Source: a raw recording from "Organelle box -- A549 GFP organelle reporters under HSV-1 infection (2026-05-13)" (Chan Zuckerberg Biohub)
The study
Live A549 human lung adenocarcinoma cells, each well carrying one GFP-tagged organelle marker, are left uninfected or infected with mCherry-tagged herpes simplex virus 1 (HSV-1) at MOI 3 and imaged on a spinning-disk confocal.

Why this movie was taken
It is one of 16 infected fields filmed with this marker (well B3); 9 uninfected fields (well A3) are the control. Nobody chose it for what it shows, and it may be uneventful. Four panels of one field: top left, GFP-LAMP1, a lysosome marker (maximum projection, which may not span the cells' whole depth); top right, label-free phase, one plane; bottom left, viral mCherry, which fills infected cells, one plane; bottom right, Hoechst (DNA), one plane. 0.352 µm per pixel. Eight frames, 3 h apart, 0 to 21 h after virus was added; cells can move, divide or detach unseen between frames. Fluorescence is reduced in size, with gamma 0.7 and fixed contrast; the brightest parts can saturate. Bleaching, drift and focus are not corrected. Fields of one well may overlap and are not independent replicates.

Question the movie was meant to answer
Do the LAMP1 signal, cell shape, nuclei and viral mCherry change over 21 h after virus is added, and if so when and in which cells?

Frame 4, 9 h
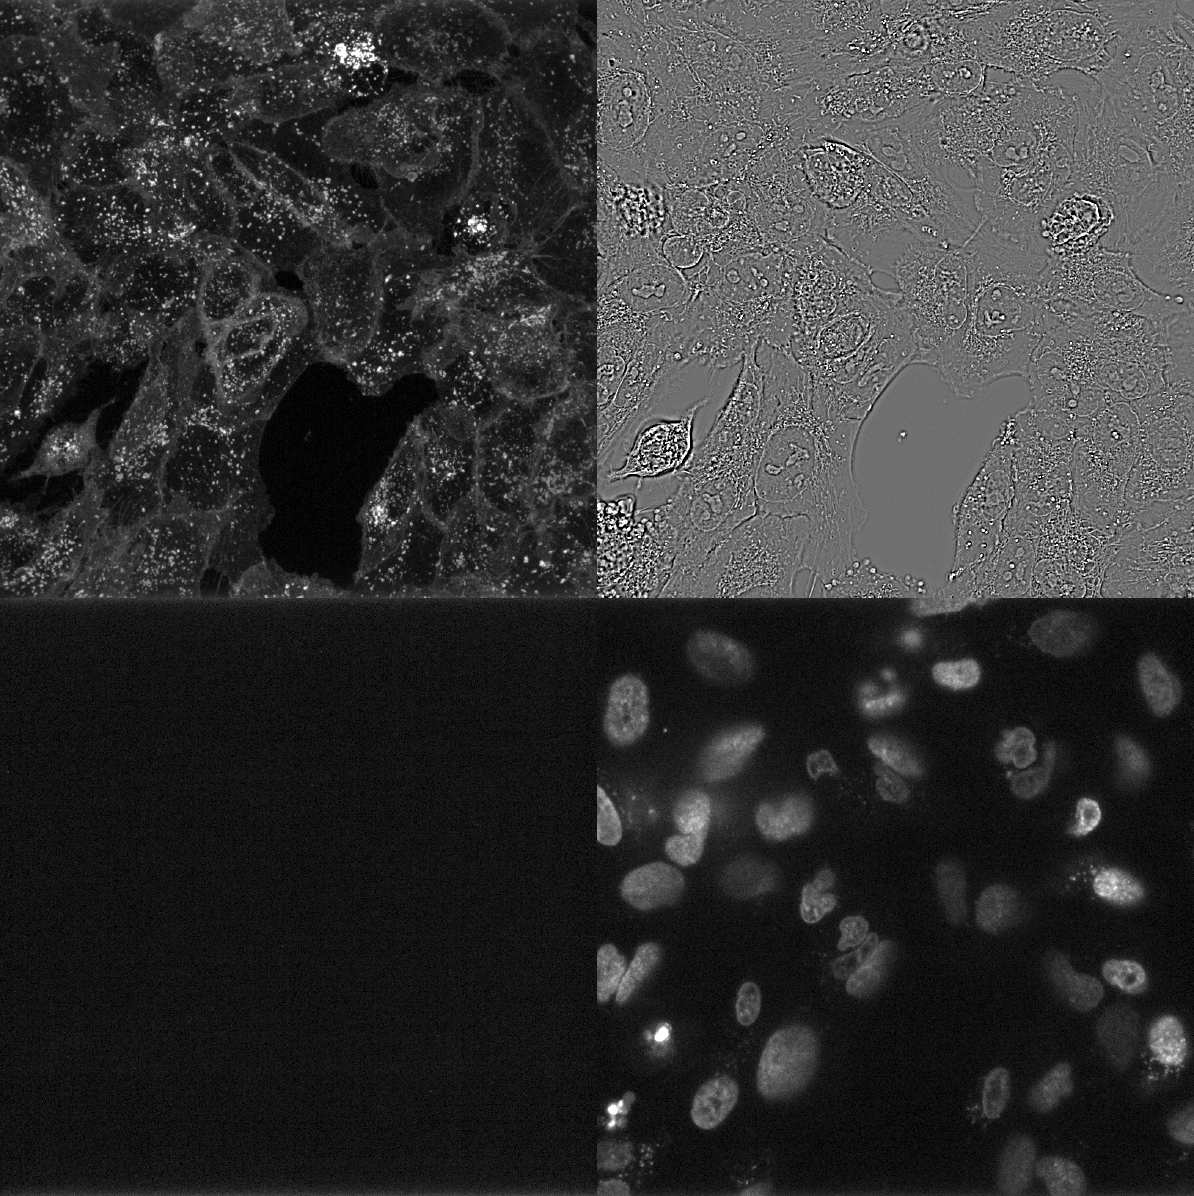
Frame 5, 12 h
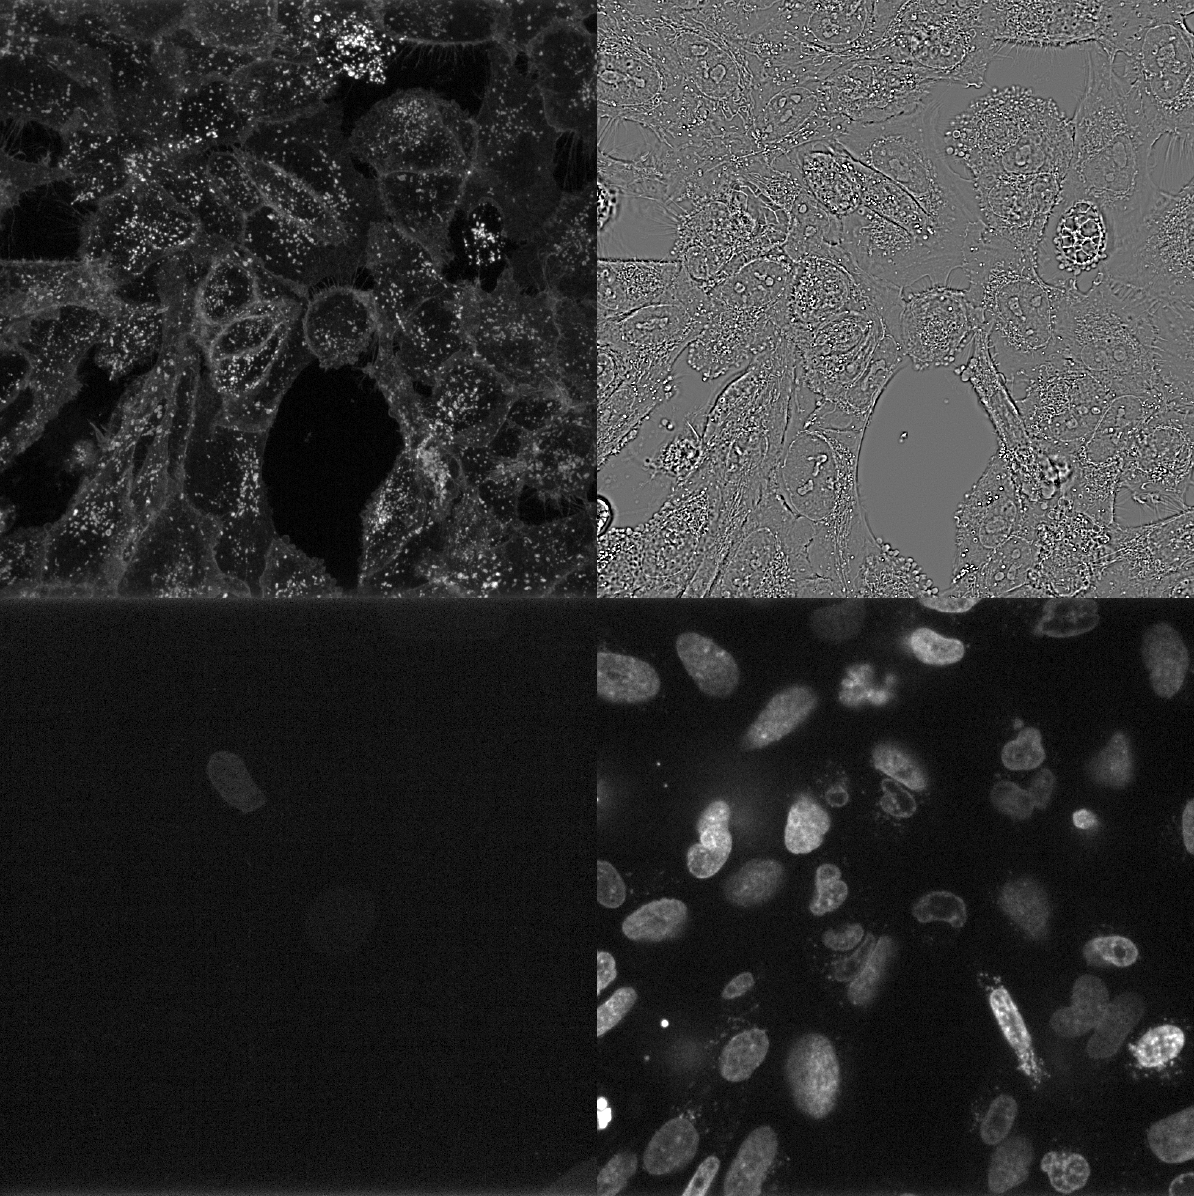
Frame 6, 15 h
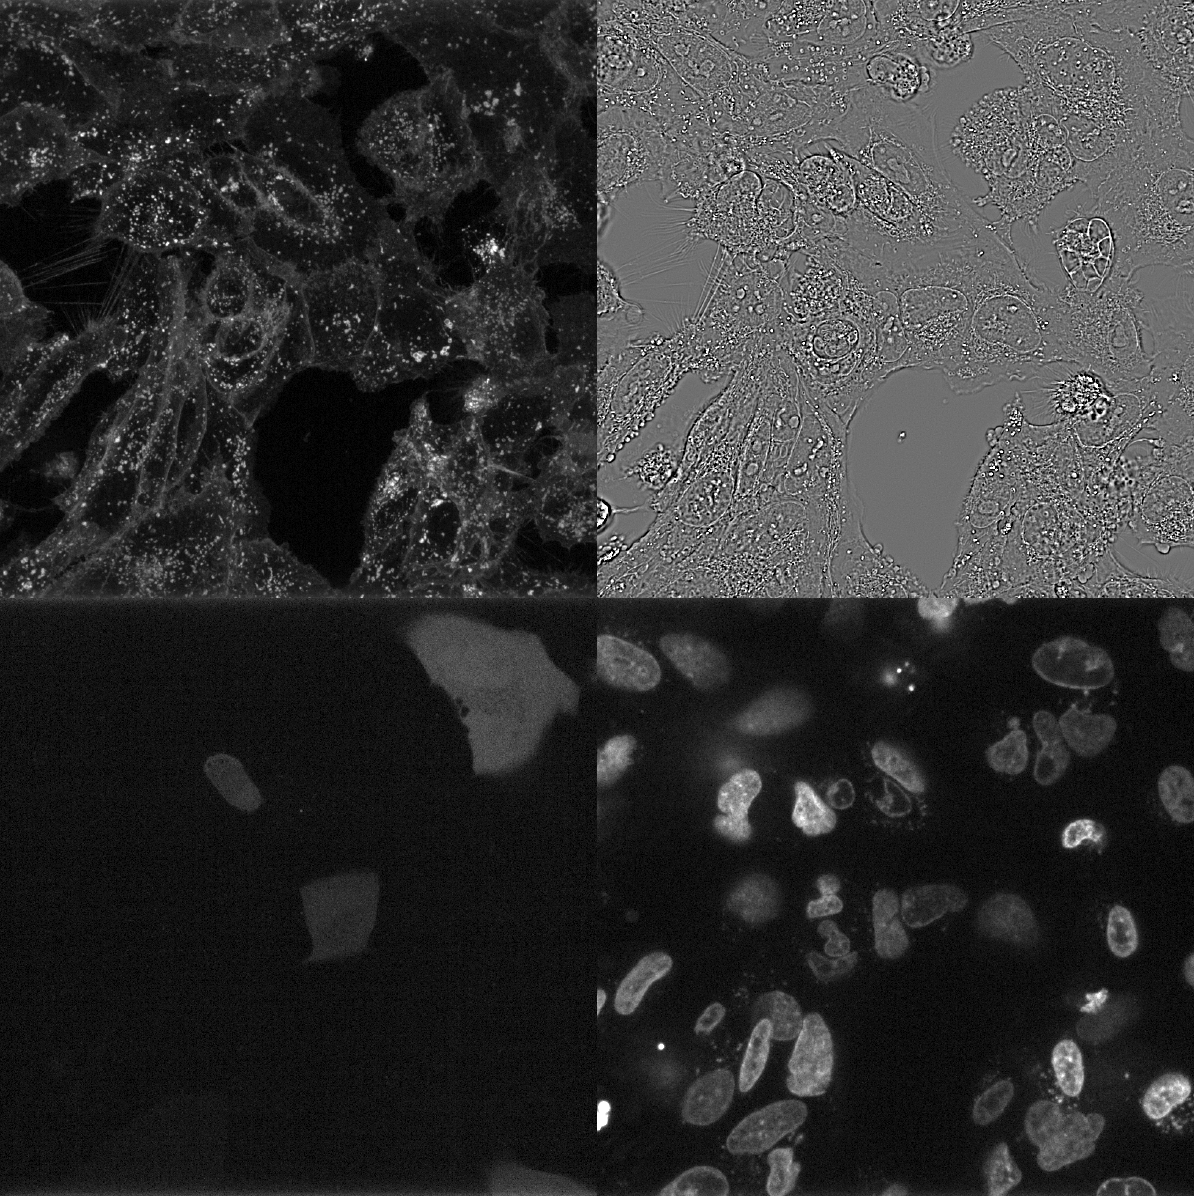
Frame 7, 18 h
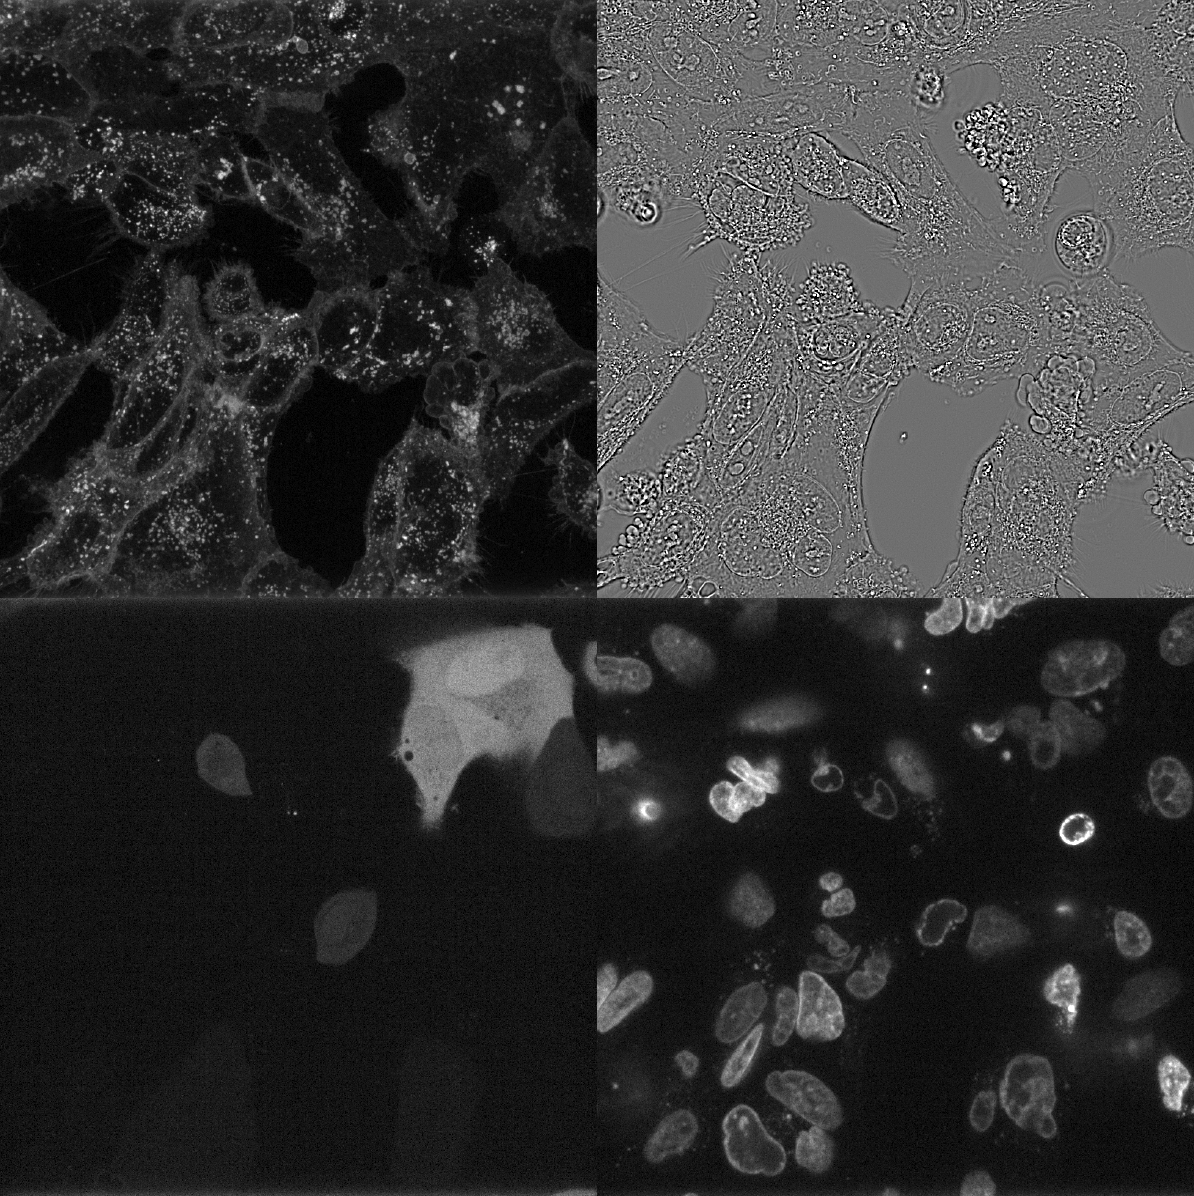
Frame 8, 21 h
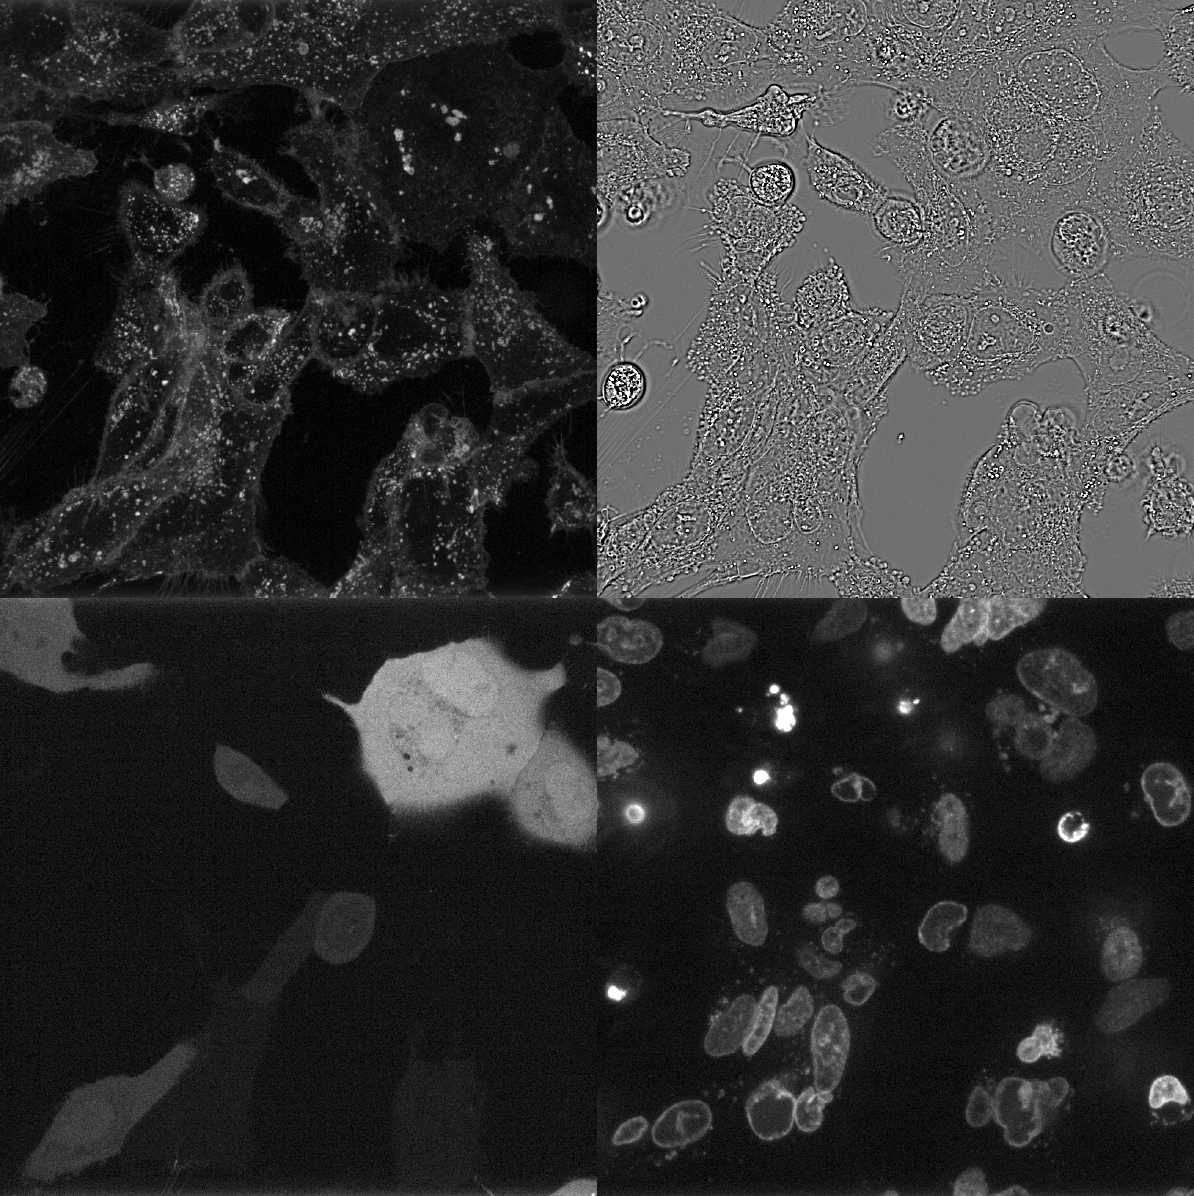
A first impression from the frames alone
Lysosomes become fewer and coarser as viral expression becomes strong. Seen: LAMP1 puncta are sparse in the brightest cell, leaving coarse clumps. Its neighbour has about 30 fine puncta while weakly positive at 18 h and about 11, with much larger clumps, once bright at 21 h (counts from the notes). Weakly positive and dark cells stay punctate, so this looks like a threshold or late-stage response. Inference: lysosomes cluster or fuse, or small LAMP1 compartments lose signal. Dilution by spreading would lower density but not enlarge clumps. A second field agrees and a third does not, and general fading could hide the smallest puncta.

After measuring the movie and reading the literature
Lysosomes clump as herpesvirus reporter becomes strong
In six of seven cells followed while the virus's red reporter became strong, many small lysosome dots gave way within about 3 to 9 hours to fewer, coarser clumps; the seventh kept its small dots.

Not run, because these files do not allow it: full 3D, a second lysosome marker, a functional probe, finer timing, a second infected well. So what follows is a change in the appearance of LAMP1, not a mechanism.

Lysosomes in these A549 cells usually appear as dozens of small LAMP1 dots. The first reader saw that cells with strong viral mCherry had a few coarse clumps. That is correct. In six of seven cells followed as mCherry rose, object density fell and object size grew. In main cell C, mCherry went from 85 to 351 between 18 and 21 h, objects from 22 to 8, half-maximum area from 2.25 to 3.46 um2. The seventh, an elongated cell in B_3_9, became bright at 21 h and stayed fine.

Main cell A is not one fixed cell: at 18 h mCherry entered a neighbouring area still full of fine dots, and the border between them was gone, probably by fusion. That area was coarse 3 h later.

Regions above mCherry 250 were both sparse and coarse in 13 of 26 cases, against 5/27 at 100-250, 1/53 at 45-100 and 6/275 below 45, and about 1% in two uninfected fields. Fields B_3_8 and B_3_9 repeat the effect; B_3_0 has no bright region. In the main field alone, correlation across all cells is absent.

Fading is real but does not predict brighter, wider objects or the contrast with dark cells in the same frames. Cell spreading and mCherry bleed-through do not fit. Earlier fine lysosomes in the same cells argue against selection. Maximum projection could stack small lysosomes or hide fine ones, and saturation may widen clumps in one very bright cell.

Loss of signal is not consistent: C, A and B_3_8 right kept theirs, but one B_3_9 cell lost 43%, and fields differ in direction. Clustering and membrane fusion cannot be told apart, and late cell stress cannot be separated from a specific viral action. The proposed threshold is weakened: intermediate cells are intermediate, one of four weakly red objects followed coarsened and another thinned, and two strongly red areas were still fine.

No paper accompanies the data. The nearest paper opened, PMC7948757, already reports juxtanuclear lysosome accumulation by HSV-1 stage. What may be new is the per-cell fall in number with growth in size, in roughly ten bright cells of one well.

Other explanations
1. Fading or bleaching: about 5% as main cause. It is real (median GFP roughly halves or more in infected fields), and dark cells also coarsen slightly with time (main half-maximum area 1.8 to 2.3; uninfected 2.0 to 2.3). It does not predict brighter peaks, nor the dark-bright difference within frames.

2. Spreading or dilution: unlikely. Area changed modestly in C (clipped by the edge, 900 to 1211 um2) and B_3_9 top right (695 to 730), while objects fell 22 to 8 and 28 to 4.

3. Cell-cell fusion as the cause: not required if, as judged by eye, C and B_3_9 top right have one nucleus. Fusion probably occurred in main A.

4. Selection of cells that already had coarse lysosomes: unlikely (about 5%); B_3_9 top right, B_3_9 bright, B_3_8 right and main C were finer earlier.

5. Late stress or impending death: obviously dead cells are excluded by eye (flat, enlarged nuclei), but a general late stress response is NOT separable from a specific viral action.

6. Projection: the maximum projection can stack small lysosomes from different depths into apparent clumps, or miss fine ones outside its range. About 15% as a main contributor; not testable without the stacks. Brighter clumps in flat cells argue partly against it.

7. Display processing: saturation can widen half-maximum area. It may affect the B_3_9 bright cell (peak 860-930 of 1000), not main A or C (peak up to 471). Downsizing merges near neighbours equally in dark cells.

8. mCherry bleed-through into GFP: unlikely; diffuse GFP is lower in bright cells (26 vs 38).

9. GFP reporter gathering in autophagosomes or multivesicular bodies: possible (about 15%); no second marker.

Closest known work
NEAREST: PMC7948757 (passages opened). Two-colour HSV-1 staging virus in human fibroblasts, live SiR-lysosome: lysosomes move to the juxtanuclear region early and accumulate near gC-rich compartments. Same: lysosome redistribution tied to a single cell's infection stage. Left as new, at most: per-cell counts and sizes of LAMP1 objects against viral reporter level in A549 cells. Only passages were read and Fig. S3C was not available, so it may already show coarsening.

PMC9262197 (passages opened): soft X-ray tomography of HSV-1-infected U2OS cells; juxtanuclear vesicles concentrate and mean width falls. Unmarked vesicles, opposite size trend.

PMC12841366 and PMC11117519 (passages opened): raised LysoTracker load and altered cathepsin activity in HSV-1-infected neuronal cells; the latter suggests inefficient fusion of late endosomes or autophagosomes with lysosomes. Bulk measurements.

PMC5676043 (passages opened): live single-cell HSV-1 proteomics; no lysosome result in the passages found.

PMC9366835 (passages opened): herpesvirus organelle contacts; nothing on HSV-1 lysosome size in the passages found.

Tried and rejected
- Absolute-threshold counts: weaker and affected by fading (21 h density 17.2 vs 34.4, p=0.0004; B_3_9 overall 29 vs 40). The cell-relative threshold was preferred, but it also lowers counts when a few clumps become very bright; the absolute count still falls in all six positive cells when first and last valid masks are compared, though C's absolute count is from a leaked mask and is not used (5 of 5 usable; B_3_8 right has no valid absolute count, so 4 of 4: A 44 to 30, B_3_8 left 84 to 37, B_3_9 bright 113 to 53, B_3_9 top right 27 to 6).
- Mean connected-object area is a weaker separator: 15 h p=0.15, 18 h p=0.03, 21 h p=0.0496.
- Within-frame correlation over all cells: density and size in B_3_8 and B_3_9 (rho -0.47/-0.72 and 0.45/0.77), not in the main field or B_3_0.
- Some masks leaked or failed (C at 21 h, B_3_8 right, B_3_8 left at 21 h). C and B_3_8 right were redone.
- mCherry exclusion at clumps: inconsistent (A at 21 h 0.88 vs 1.03; others about 1 or above). mCherry is one plane.
- Overlap between infected fields was not tested; cells look different by eye.

